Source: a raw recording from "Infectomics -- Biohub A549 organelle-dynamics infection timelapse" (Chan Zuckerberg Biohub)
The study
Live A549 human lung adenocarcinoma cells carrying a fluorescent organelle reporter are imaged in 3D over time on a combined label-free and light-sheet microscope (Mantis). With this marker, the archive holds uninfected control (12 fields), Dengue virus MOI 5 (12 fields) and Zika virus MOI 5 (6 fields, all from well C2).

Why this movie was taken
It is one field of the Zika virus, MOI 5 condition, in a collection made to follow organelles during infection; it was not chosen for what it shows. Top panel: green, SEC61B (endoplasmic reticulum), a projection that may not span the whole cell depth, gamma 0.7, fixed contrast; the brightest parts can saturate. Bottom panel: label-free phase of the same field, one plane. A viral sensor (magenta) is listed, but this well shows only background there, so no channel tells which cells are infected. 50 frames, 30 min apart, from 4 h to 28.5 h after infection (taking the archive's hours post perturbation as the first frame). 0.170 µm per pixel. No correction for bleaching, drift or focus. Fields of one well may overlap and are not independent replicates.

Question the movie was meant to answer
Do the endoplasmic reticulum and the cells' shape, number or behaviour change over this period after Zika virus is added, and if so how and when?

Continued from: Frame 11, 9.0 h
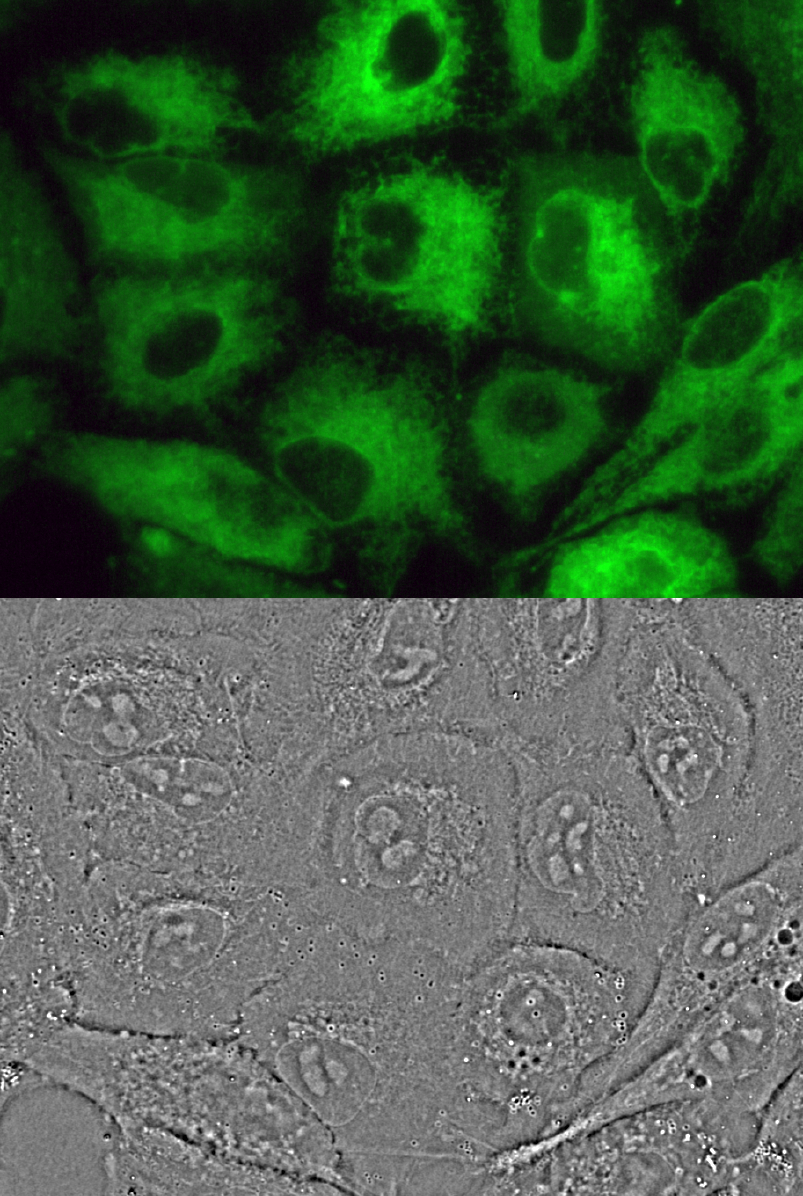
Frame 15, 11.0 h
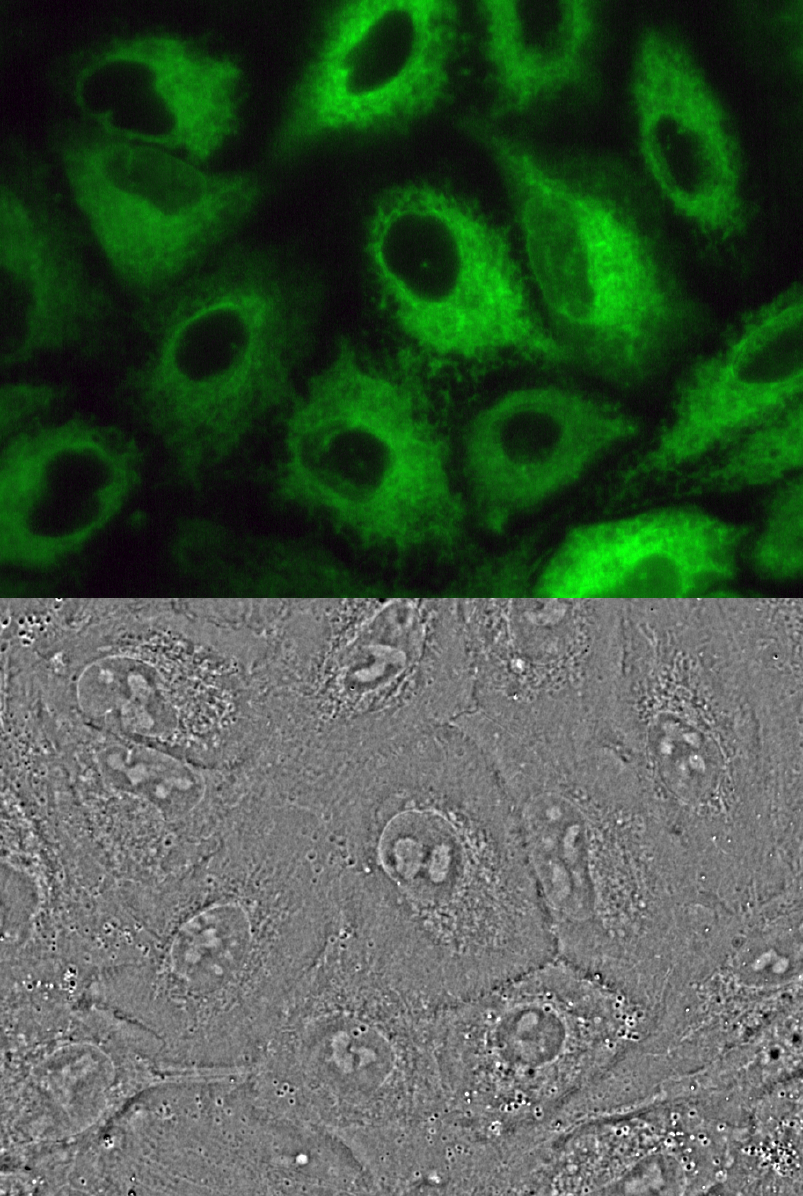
The cells are rearranging as a sheet, and their nuclei and ER follow. The migrating granular cell at the lower-left gap has moved outward into the open space, its nucleus now clear and its trailing side drawn into a thin process toward its neighbours. At upper right a cell lengthens, its nucleus becoming oval and ER extending to both ends.

The large central cell keeps a deep nuclear cleft until 10.5 h, then loses it by 11 h. A SEC61B spot inside the nuclear outline, near the cleft's inner end and present since 4.5 h, outlasts the cleft, perhaps a narrow envelope invagination seen end-on. Below it, SEC61B increasingly covers one side of another nucleus from 10 h, either ER sliding over it or a shallow fold.

The tailed daughter has become more tapered, and its envelope spots are gone; its ER still lies on one side of the nucleus, which fits a stable polarity better than viral remodelling. The large dark bodies near the daughters at right are no longer evident, so vacuolation is not clearly progressing, although those cells have partly left the field. No Zika-specific ER change is evident.

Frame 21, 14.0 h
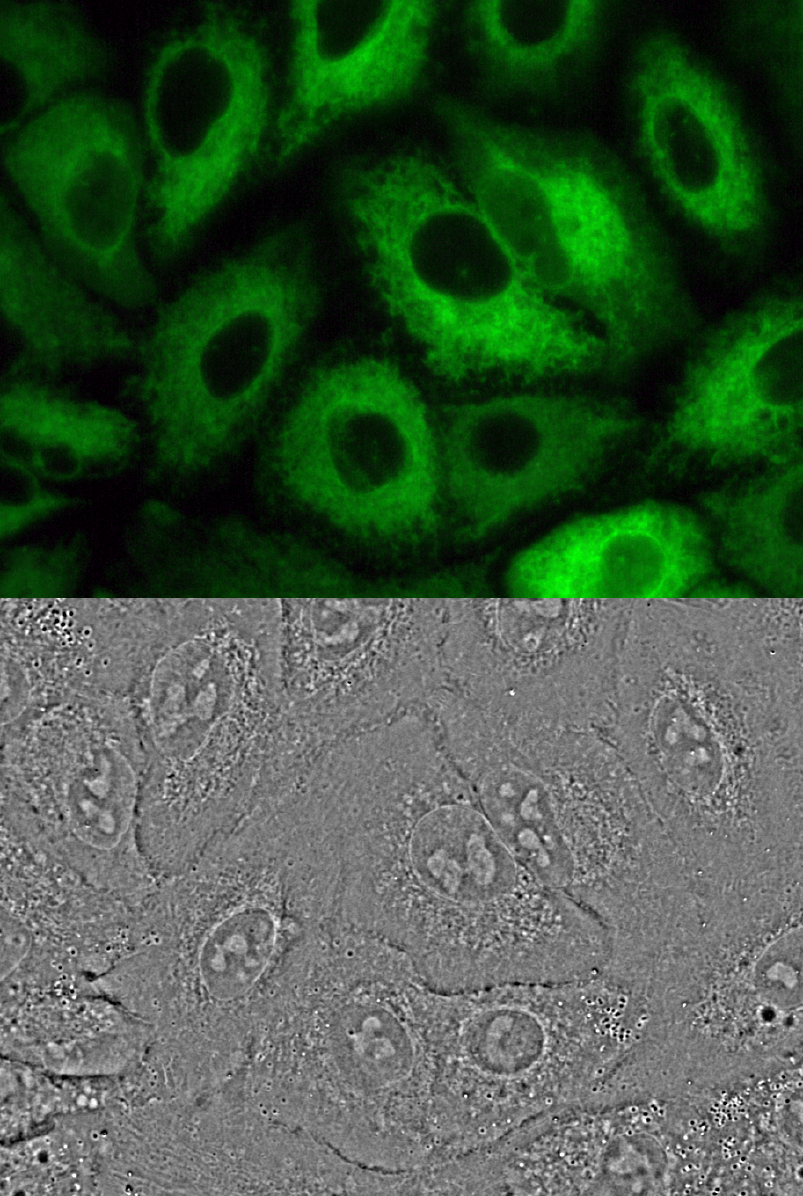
The migrating cell beside the gap has divided. It contracts by 12.5 h with its thin process still anchored behind it, becomes a phase-bright ball at 13 h, and by 13.5 h shows two bodies, one already with SEC61B around a small nuclear compartment. By 14 h both have flattened and are separated by a clear boundary; the upper one encloses two small compartments, probably lobes of a cleft nucleus, though the edge of the field hides part of the sequence. Continued division argues against a general cell-cycle block.

The large central cell swings its nucleus against its neighbour's from about 12.5 h and spreads its ER into a broader network. The neighbour, the tailed daughter, has a nucleus that narrows at the contact by 13 h, probably from compression. Its one-sided ER mass dates from its own division and has not clearly grown, so it is weak evidence for a viral replication compartment.

At upper left, two cells separate and the notched nucleus of the brighter one becomes oval. Below the central cell, the nuclear fold or overlying ER largely clears, favouring reversible deformation. The central SEC61B spot persists, consistent with a stable invagination.

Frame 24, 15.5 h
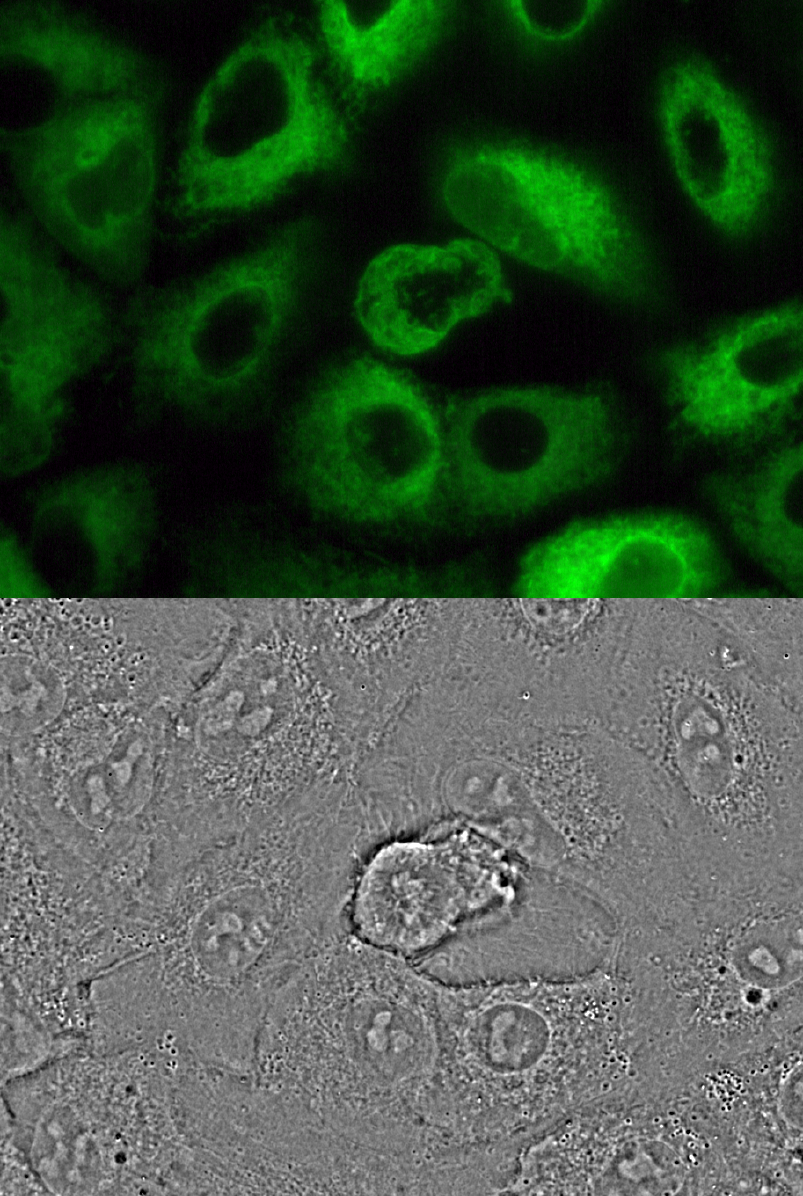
The large central cell is probably entering mitosis, dismantling its nucleus and pulling its ER inward. It stayed spread through 15 h, but by then its nucleus had become rounder and its nucleoli had faded in phase, as expected when chromosomes condense in prophase; the SEC61B spot inside also brightened, perhaps as the invagination deepened. By 15.5 h the cell has contracted into a phase-bright, bean-shaped body, and its lacy ER has become curved layers around a ragged clearing, probably the chromosome and spindle region. Its irregular edge leaves death possible, but the preceding nuclear changes and the ER's resemblance to the earlier mitotic cell favour prometaphase.

In the dim upper-left cell, the upper daughter of the 4 h division, dense ER forms a small ring in the concavity of a bean-shaped nucleus by 15 h. In other human cells Zika condenses ER into a toroid beside a bean-shaped nucleus, in 23% of infected cells at 12 h and 79% at 24 h (PMC8699624). This is the first good candidate for such a viroplasm, though ER packed around the centrosome could look similar.

At the lower-left gap, the upper daughter has a flattened nucleus with nucleoli by 15 h, supporting completed division; a separate dim cell with dark bodies now spreads below it.

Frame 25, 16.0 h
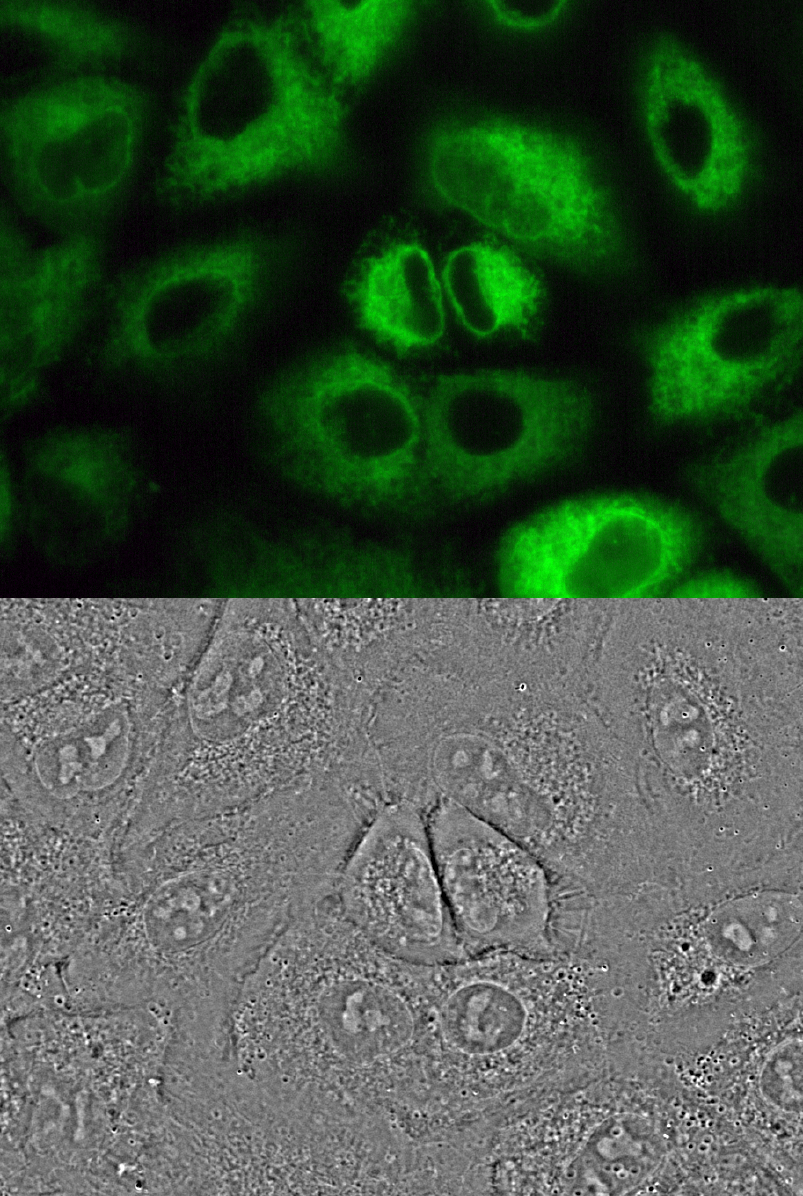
The large central cell has divided within half an hour, which confirms mitosis and removes the doubt about death. Two daughters now meet along a straight, phase-dark boundary, with retraction fibres still anchoring their outer edges. SEC61B has changed from curved layers around a ragged clearing to a thin, apparently continuous rim around each nucleus, so the envelope has largely re-formed.

Both nuclei are narrow ovals lying parallel to the division plane, probably still carrying the flattened shape of the anaphase chromosome plates. Most ER is packed on the sides facing away from the sister, perhaps around the centrosomes at the former spindle poles. Fine ER strands already extend outward as the cells begin to respread. Their brighter SEC61B fits dense packing in small, thick cells rather than new synthesis.

The dim upper-left cell keeps its dense ER against the cleft of its nucleus, so it remains a candidate viral compartment. The neighbour's broader one-sided ER, unchanged since its own division, is not.

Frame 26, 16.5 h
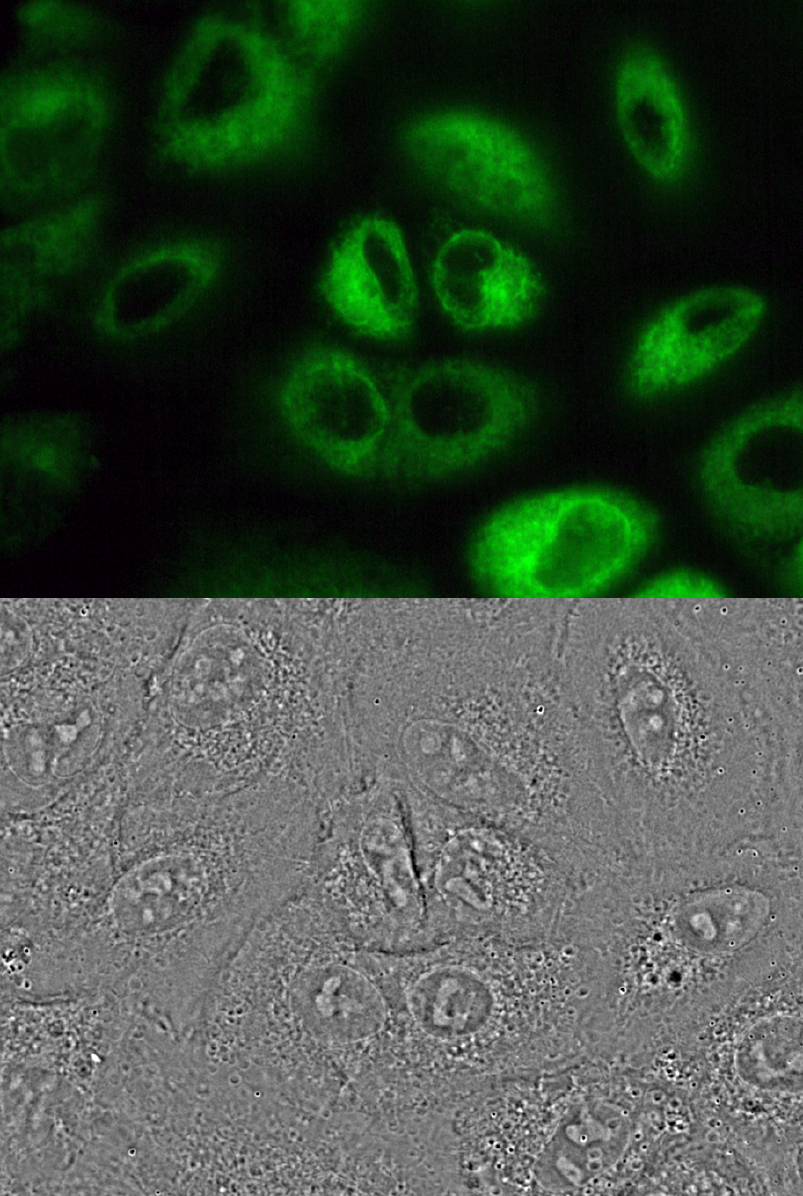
The two new daughters are flattening into interphase, and their nuclei are expanding at different rates. The right-hand nucleus has changed from a narrow oval to a broad, nearly round one within half an hour, probably because restored import and chromatin decondensation are inflating it. Its SEC61B rim dips inward where the ER is packed on the side away from the sister, making a cleft like those seen after the earlier divisions, and a faint strand inside may be a small envelope fold. The left-hand nucleus remains narrow, although ER now also lies on its sister-facing side; slower expansion or a different tilt could explain the difference.

In phase, both cells have lost their thick, dark outlines and most retraction fibres, and nucleolus-like bodies are visible, all consistent with respreading.

Elsewhere, the upper neighbour's nuclear rim and much peripheral ER blur while phase shows intact, spread cells, so a focus change is likelier than ER loss. The compact ER patch in the dim upper-left cell stays bright against its nucleus through this change; whether it is viral remains open.

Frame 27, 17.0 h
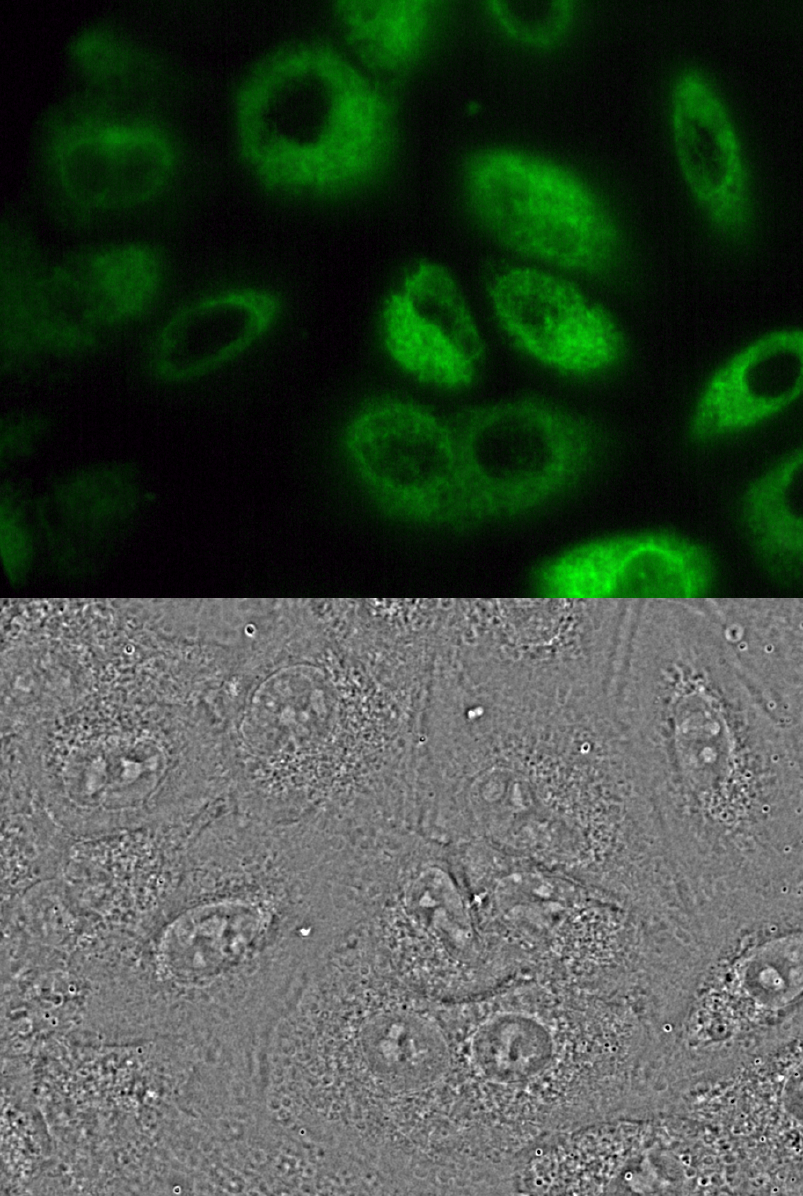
The left-hand daughter's nucleus is catching up with its sister's. It was a narrow oval half an hour ago; SEC61B now borders a wider nuclear area, with the dense ER on the outer side bulging against it, and phase shows a broader oval with distinct nucleoli. This favours delayed expansion over a lasting difference between the sisters, although some tilt could contribute.

The right-hand daughter has lengthened away from its sister, and a fine ER mesh now covers much of its nucleus, hiding the sharp rim. Phase still shows nucleoli there, so the imaged plane probably cuts ER above or below an intact nucleus. The straight, dark boundary between the sisters has shortened and softened as they flatten. A bright dot on it could be a midbody remnant, but similar particles lie elsewhere, so debris is equally possible.

The whole field has shifted together, which is stage drift rather than migration. In the dim upper-left cell, compact ER still sits in the concavity of the bean-shaped nucleus, about three times brighter than the cytoplasm around it. The other cells keep their ER layout.

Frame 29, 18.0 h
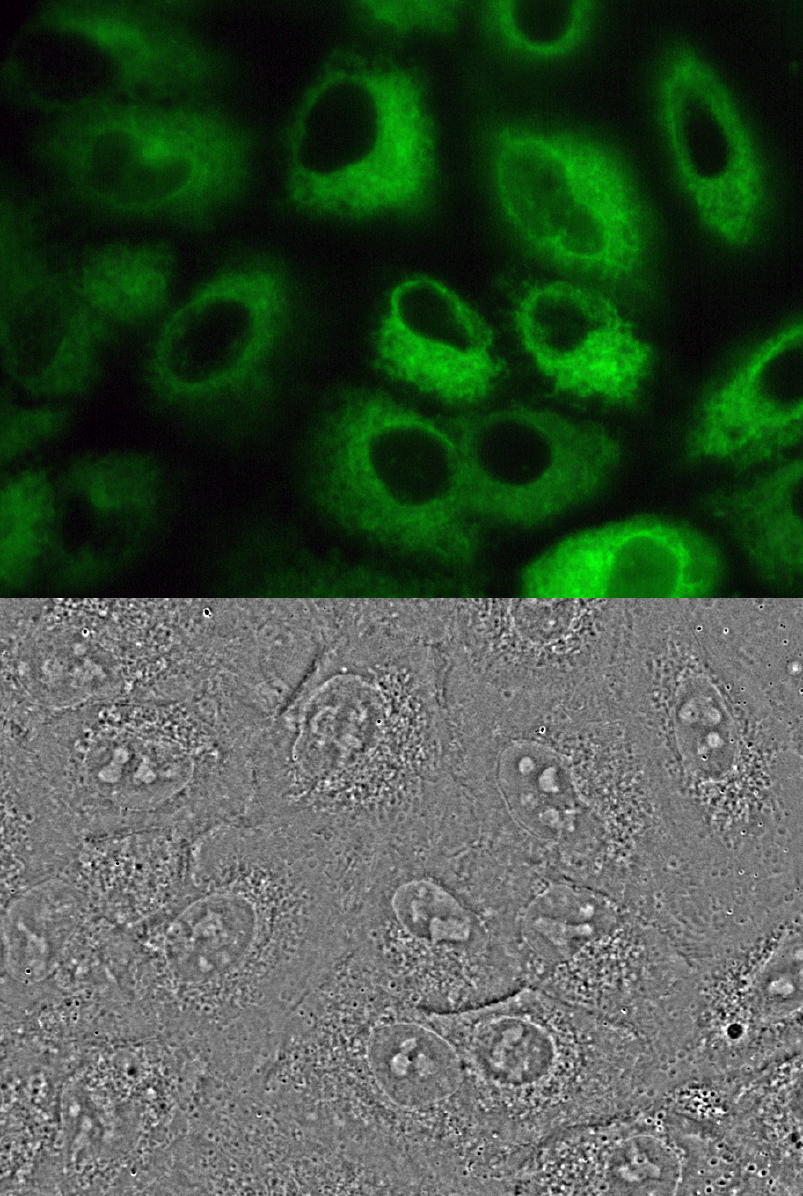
The two central daughters are completing their return to interphase and moving apart as they spread. By 17.5 h each has a clear, SEC61B-rimmed nucleus, and the mesh over the right-hand nucleus is gone, supporting the earlier view that the imaged plane had grazed an intact nucleus. The left-hand nucleus has lost its bulging indentation and its ER mass now lies lower along its side, so nucleus and ER have probably turned together. Ragged ER fringes suggest tubules extending into the thin cytoplasm. Phase no longer shows the dark boundary or the bright dot between them, leaving the midbody reading unsupported.

The upper neighbour's nuclear rim is sharp again, with a notch near one end, which confirms that its blur was focal. Below, the right-hand cell of the adjoining pair gains a strong phase edge, perhaps by retracting and thickening, but its nucleoli persist, so mitotic entry is unproven.

In the dim upper-left cell, the compact ER has stayed beside the nucleus for about three hours and now fills a deep notch in it. Unlike the clefts that smooth after division, this one lasts, which strengthens it as a candidate viral compartment without proving it.

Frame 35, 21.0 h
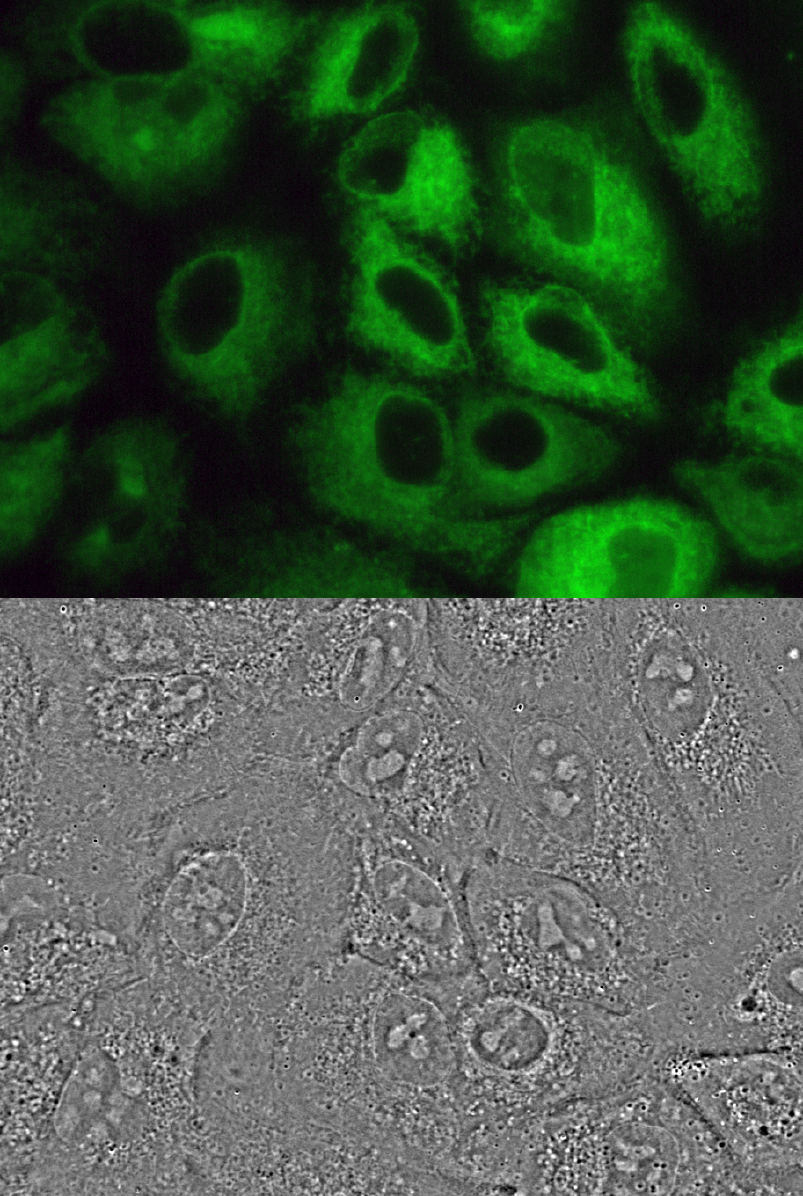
The cell above the central daughters has gone through mitosis. At 18 h its nucleus was already mottled in phase, probably condensing chromosomes. By 18.5 h it was a round ball with curved ER layers around a ragged clearing, and by 19 h two daughters. SEC61B rims deeply indented nuclei by 20 h, with ER packed on one side. The upper nucleus is now a smooth oval; the lower is rounding but keeps its ER mass, repeating the recovery seen after earlier divisions. At the lower-right edge, a dim spread cell rounds up by 19.5 h, and from 20 h a thick cell respreads there, so it probably divided too, mostly out of view.

Compact ER is now seen in three dim cells at left. In the upper-left cell it is a small dense body beside or over the nucleus, which makes the nucleus look split at 21 h. A band of dense ER has appeared beside the nucleus of the cell above it, and in the lower-left cell a patch from 18.5 h fills a nuclear notch and has brightened. In other A549 cells Zika replication vesicles and modified ER cluster on one side of the nucleus, in about 80% of infected cells by 24 h (PMC13288479). These masses fit that pattern, but nothing here labels virus.

